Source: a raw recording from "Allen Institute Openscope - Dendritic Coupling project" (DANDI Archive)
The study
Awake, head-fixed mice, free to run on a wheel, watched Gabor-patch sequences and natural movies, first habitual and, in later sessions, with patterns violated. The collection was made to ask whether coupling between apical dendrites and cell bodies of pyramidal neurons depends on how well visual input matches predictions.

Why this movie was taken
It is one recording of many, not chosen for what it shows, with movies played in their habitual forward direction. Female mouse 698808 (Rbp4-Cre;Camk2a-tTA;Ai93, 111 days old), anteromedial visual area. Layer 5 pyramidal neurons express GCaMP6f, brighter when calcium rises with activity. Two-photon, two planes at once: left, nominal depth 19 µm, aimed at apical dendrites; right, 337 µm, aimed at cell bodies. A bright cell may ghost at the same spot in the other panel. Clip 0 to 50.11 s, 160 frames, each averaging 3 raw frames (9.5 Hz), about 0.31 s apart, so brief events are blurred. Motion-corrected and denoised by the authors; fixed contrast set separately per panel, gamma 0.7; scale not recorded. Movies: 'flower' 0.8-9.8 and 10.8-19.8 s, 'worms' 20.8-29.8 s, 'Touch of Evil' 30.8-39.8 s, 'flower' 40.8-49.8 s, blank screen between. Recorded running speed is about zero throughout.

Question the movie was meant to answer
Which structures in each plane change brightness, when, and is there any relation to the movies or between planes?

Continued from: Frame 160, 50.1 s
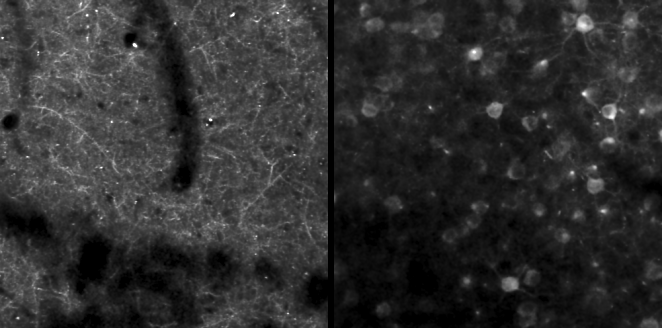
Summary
Layer 5 pyramidal neurons integrate input at their cell bodies and, through apical tufts in layer 1, receive long-range feedback. GCaMP6f reports calcium from spikes and dendritic events in both compartments. Here the neurons fired sparsely and mostly one at a time. Early activity was isolated: a lower-edge soma at 1.6 s, a long curved layer 1 dendrite at 4.4–4.7 s, single somata, and branch-restricted layer 1 events at 8.5–8.8 s. Activity grew late in the second flower movie, when three somata and several layer 1 branches were bright together at 16.7 s. It continued across the blank into worms, with the ring-shaped soma at 19.9 s, a trunk-like spot and spread-out branches at 20.2–20.5 s, and the middle soma bursting repeatedly at 20.8–22.7 s. Layer 1 neuropil brightened slowly over 15–20.5 s and fell again by 27 s. The upper-right soma burst at 23.3 s and more weakly at 25.8–26.5 s, when scattered layer 1 puncta lit. Activity was sparser through Touch of Evil and the last flower movie, with strong single events at 33.4, 36.9, 38.1, 40.0, 42.2, 46.0 and 47.6 s. Dendrites usually cleared calcium before somata. With the mouse stationary, running cannot explain these changes.

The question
The movie answers partly. It clearly shows somata, proximal dendrites, probable trunks, layer 1 branches and puncta changing brightness.

Its relation to the movies is unproven. One upper soma began firing about 6, 5 and 5 s into the three flower showings; the lower-edge soma flared within 1 s of the first two onsets but not the third; the curved dendrite lit 3.6 s into the first showing and faintly at 3.7 s into the second. But the upper soma also fired in the final blank, and its timing is not clearly beyond chance for three repeats. In a recording of the same field four days earlier, with the mouse running, it did not fire at that point of flower.

Coupling between planes is better supported. The angled branch lit with the right-hand soma at 16.7 s, and in two other recordings of the same field it lit again with that soma's stronger events. The bar-like trunk and its layer 1 segments rose together weakly at 42.9 s and strongly at 46.0 s, and again on the following day. The low spot and its lower-left branch, paired at 20.2–20.5 s, also paired in the earlier recording. Weaker somatic events left these branches dark. That fits published work in primary visual cortex, where tuft events almost always accompany somatic ones but around 40% of somatic events attenuate before the tuft (PMC6974354). Timing alone still cannot prove shared identity.

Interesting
First, the middle soma looked almost equally bright at 16.7, 20.8–22.7, 33.4 and 40.0 s, yet the branches left of the vessel lit strongly only at 20.8–22.7 s. Its unclipped ghost shows those bursts were at least twice as large as the others, so if they share a cell, tuft recruitment may depend on burst strength; coincident feedback is not excluded. Confidence is moderate; tracing the cell in a volume stack and imaging both compartments faster would test it.

Second, scattered layer 1 puncta lit together at 25.8–26.5 s, some in rows, and largely faded together by about 28 s. They could be boutons of one labelled axon, since layer 1 label in this Cre line may be axonal as well as dendritic (PMC11469677), so this plane may report output as well as dendrites. Confidence is low to moderate; single-cell reconstruction or a presynaptic-targeted indicator would test it.

Third, events clustered from about 16 to 27 s, across two movies and a blank, as the neuropil signal rose and fell. This could reflect a slow change in arousal or network state despite no running; cortical state does fluctuate with the pupil in quiet waking (PMC5105162). The signal over the vessel rose too, so part may be out-of-focus light. Confidence is low, from one episode; pupil or facial tracking over many repeats would test it.

